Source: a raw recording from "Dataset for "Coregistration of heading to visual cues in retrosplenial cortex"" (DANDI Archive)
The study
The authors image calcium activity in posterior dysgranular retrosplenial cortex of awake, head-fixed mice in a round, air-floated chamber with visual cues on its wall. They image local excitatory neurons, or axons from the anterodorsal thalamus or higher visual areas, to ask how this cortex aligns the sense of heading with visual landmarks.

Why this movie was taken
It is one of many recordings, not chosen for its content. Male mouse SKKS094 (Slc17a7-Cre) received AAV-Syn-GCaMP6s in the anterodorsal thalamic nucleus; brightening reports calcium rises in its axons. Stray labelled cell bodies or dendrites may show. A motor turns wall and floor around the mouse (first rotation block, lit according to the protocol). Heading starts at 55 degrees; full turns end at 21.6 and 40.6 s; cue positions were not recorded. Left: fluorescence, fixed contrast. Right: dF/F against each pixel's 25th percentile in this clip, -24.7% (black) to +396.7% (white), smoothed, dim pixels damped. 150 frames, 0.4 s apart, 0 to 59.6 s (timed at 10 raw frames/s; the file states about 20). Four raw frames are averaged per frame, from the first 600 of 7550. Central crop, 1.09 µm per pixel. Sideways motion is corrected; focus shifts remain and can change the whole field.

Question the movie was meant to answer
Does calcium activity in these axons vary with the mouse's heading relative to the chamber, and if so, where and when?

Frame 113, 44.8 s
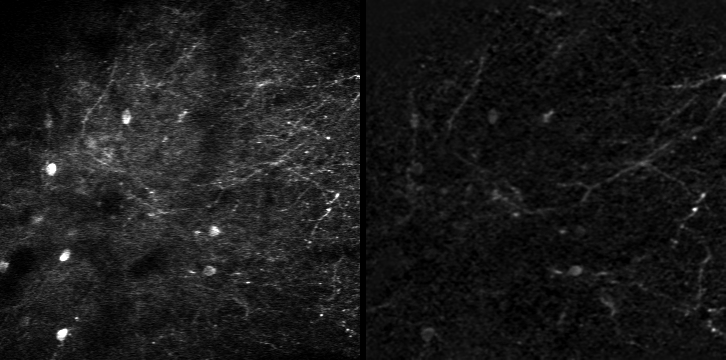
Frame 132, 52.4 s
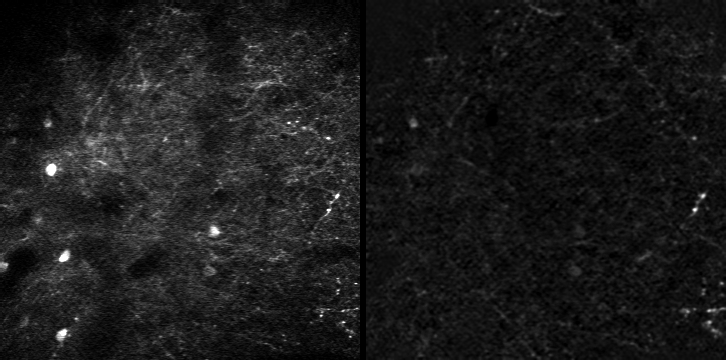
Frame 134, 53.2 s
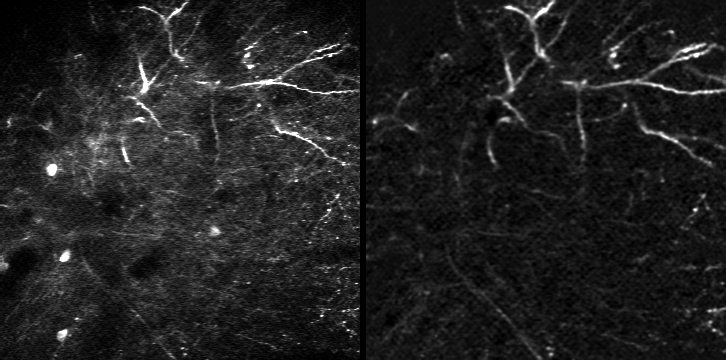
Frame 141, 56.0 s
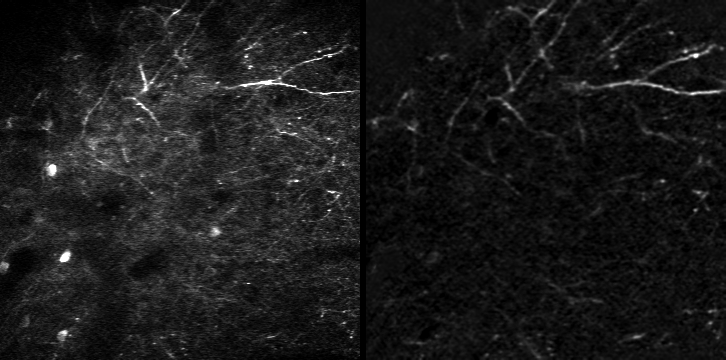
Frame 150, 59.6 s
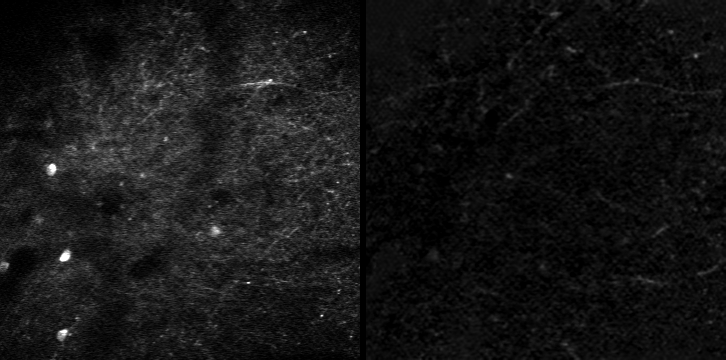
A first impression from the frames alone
A rare large event lights thick, smooth, branching processes, as a dendritic calcium event would. Seen: at least four thick groups of branches rise together at 52.8-53.2 s after no evident activity on these paths, stay high to about 54.4 s, then fade for several seconds. Much of their length is smooth, with Y-shaped junctions, although some ends on the right carry blobs. Established: apical tuft dendrites of cortical pyramidal cells can have global calcium events, and the background allows for stray dendrites. Inference: this may be one or a few labelled retrosplenial neurons rather than thalamic axons. If so, the strongest late signal reports local output or dendritic integration, not input. A synchronized thalamic burst, or a plane change exposing active fibres, remains possible.

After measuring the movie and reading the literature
Axon-labelled movie probably shows local dendrites flashing together
In one recording meant to show thalamic axons in mouse retrosplenial cortex, a widely branching tree lit up once, all together, and much of it lit together once more in a second recording of the same place, which fits the dendrites of a local neuron better than incoming fibres, although no cell body or trunk could be traced.

This movie was taken to watch axons from the anterodorsal thalamus. The tests that would settle what lit up at 52.8 s, tracing to a trunk or soma, spine imaging and histology, cannot be run on it, and the width and bead measures I tried did not tell dendrite from axon. What follows is therefore a likely identification, not a proven one.

Seen: forking, mostly smooth processes spread over hundreds of micrometres brighten together. With local background removed, 9 of 9 branches rise within one 0.4 s frame of each other, and 8 of 9 never pass 0.3 of that size between 4.8 s and the event. The signal fades with a time constant of about 2.1 s. Off-branch brightness does not change and sideways shift is at most 0.4 px. Structure correlation drops slightly and three of five bright blobs dim, so a small plane change may coexist. Frame averaging hides onset differences below 0.4 s. The event is clear in raw fluorescence, so the change panel did not create it.

One other clip shows this field: rec_16005699, same mouse, registered within half a pixel. One matching event occurs there: template match about 0.4, against 0.157 for the best of 2,000 displaced or mirrored placements. Seven of nine branches exceed chance, uncorrected; two do not, and the right fork is weak. A different focal depth could explain that, but this is inference. Against a clean unit, 10 of 15 masks drawn from that second event also brighten at other times, perhaps through overlapping fibres. Branch correlation outside the main event is near zero with local background.

A local pyramidal tuft fits best: in V1, sibling tuft branches correlate at 0.92 and events are mostly global (PMC6974354). I put local dendrites at about 85%, a single pyramidal cell at about 60%, and thalamic axons at about 12%, since one axon's arbour would also light and recur as a unit. Dendritic spike versus back-propagating firing is untested.

Heading does not trigger the event on every pass: 1 of 3 passes through 287 degrees in the main clip, and the repeat began near 122-130 degrees. Two events cannot measure tuning.

I found no mention of dendrites in the ADN recordings in the passages read. Tuft-wide events are known in other areas; the closest retrosplenial study was not accessible. What remains is practical and limited to this field of this mouse: its brightest late signal should not be taken as thalamic input without checking.

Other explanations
1. One wide thalamic arbour, or several axons firing together. For: ADN was the injection target; branches of one axon would also rise and recur together; some ends are beaded; shape measures do not exclude it. Against: smooth Y-forked tapering segments, long unbroken objects (185 px against at most 62 px in SKKS092, noise-dependent), a radiating point in another event. About 12%.
2. Focus shift exposing already active processes. For: lasting fall in structure correlation and dimming of 3 of 5 blobs. Against: unchanged off-branch median, 1,154 px falling by more than 20 levels against 7,462 rising, decay with tau 2.1 s while structure correlation does not recover. About 2% as the cause; a small plane change may coexist and may affect amplitudes.
3. Local interneuron dendrites: about 2%, included in the 85%. Glia or other: about 1%; thin forked processes rising within 0.4 s over hundreds of µm would be unusual.
4. Processing of the raw data. Averaging four raw frames hides onset differences below about 0.4 s, so 'together' means only that. The 25th-percentile dF/F panel can exaggerate contrast, but the event is plain in raw fluorescence. Rigid shifts cannot create branches. A single plane breaks one tree into pieces. The 60 s excerpt makes 'rare' untestable. Splice or repeated frames: no sign in frame differences.

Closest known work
Nearest opened: PMC6974354 (passages). Same: awake mouse, GCaMP6, widespread highly correlated tuft signals (r = 0.92). Different: V1, deliberately labelled and reconstructed cells. Left as new: only that such an event probably occurs in dysgranular retrosplenial cortex inside an axon-labelled recording.
PMC11677229 (passages): barrel cortex tuft-wide events over >100 µm, a few per minute, with the same single-plane ambiguity; intentional labelling.
PMC5387186 (passages): rat anatomy of cortical input to anterior thalamus.
PMC11576142 (passages): AAV serotypes in inferior colliculus and cerebellum.
PMC8233040 (abstract only): anterior thalamic drive of granular retrosplenial pyramidal cells.
Voigts and Harnett 2020 (retrosplenial somatic and dendritic coding): not opened; seen only as the source paper's reference 66 and not returned by search. It may already cover retrosplenial tuft events.

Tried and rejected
FWHM and bead index as axon/dendrite classifiers: failed. Independent activation of branches: rare in the main clip (1 of 9) but frequent in rec_16005699 (10 of 15 masks), so the test supports and weakens the reading respectively. Coupling outside the event: 0.36 with coarse and 0.03 with local background in the main clip, 0.34 in rec_16005699. Looking for the frame-80 and frame-150 trees of rec_16005699 in the main clip: not found, best 0.11 and 0.15 against 0.90 and 0.92 in their own clip. Lower-field diagonal fibres lit with the event in both clips by eye, not quantified. Two scripts failed (a check partly, completed). Only about 1 of 12.5 min of each recording was available.

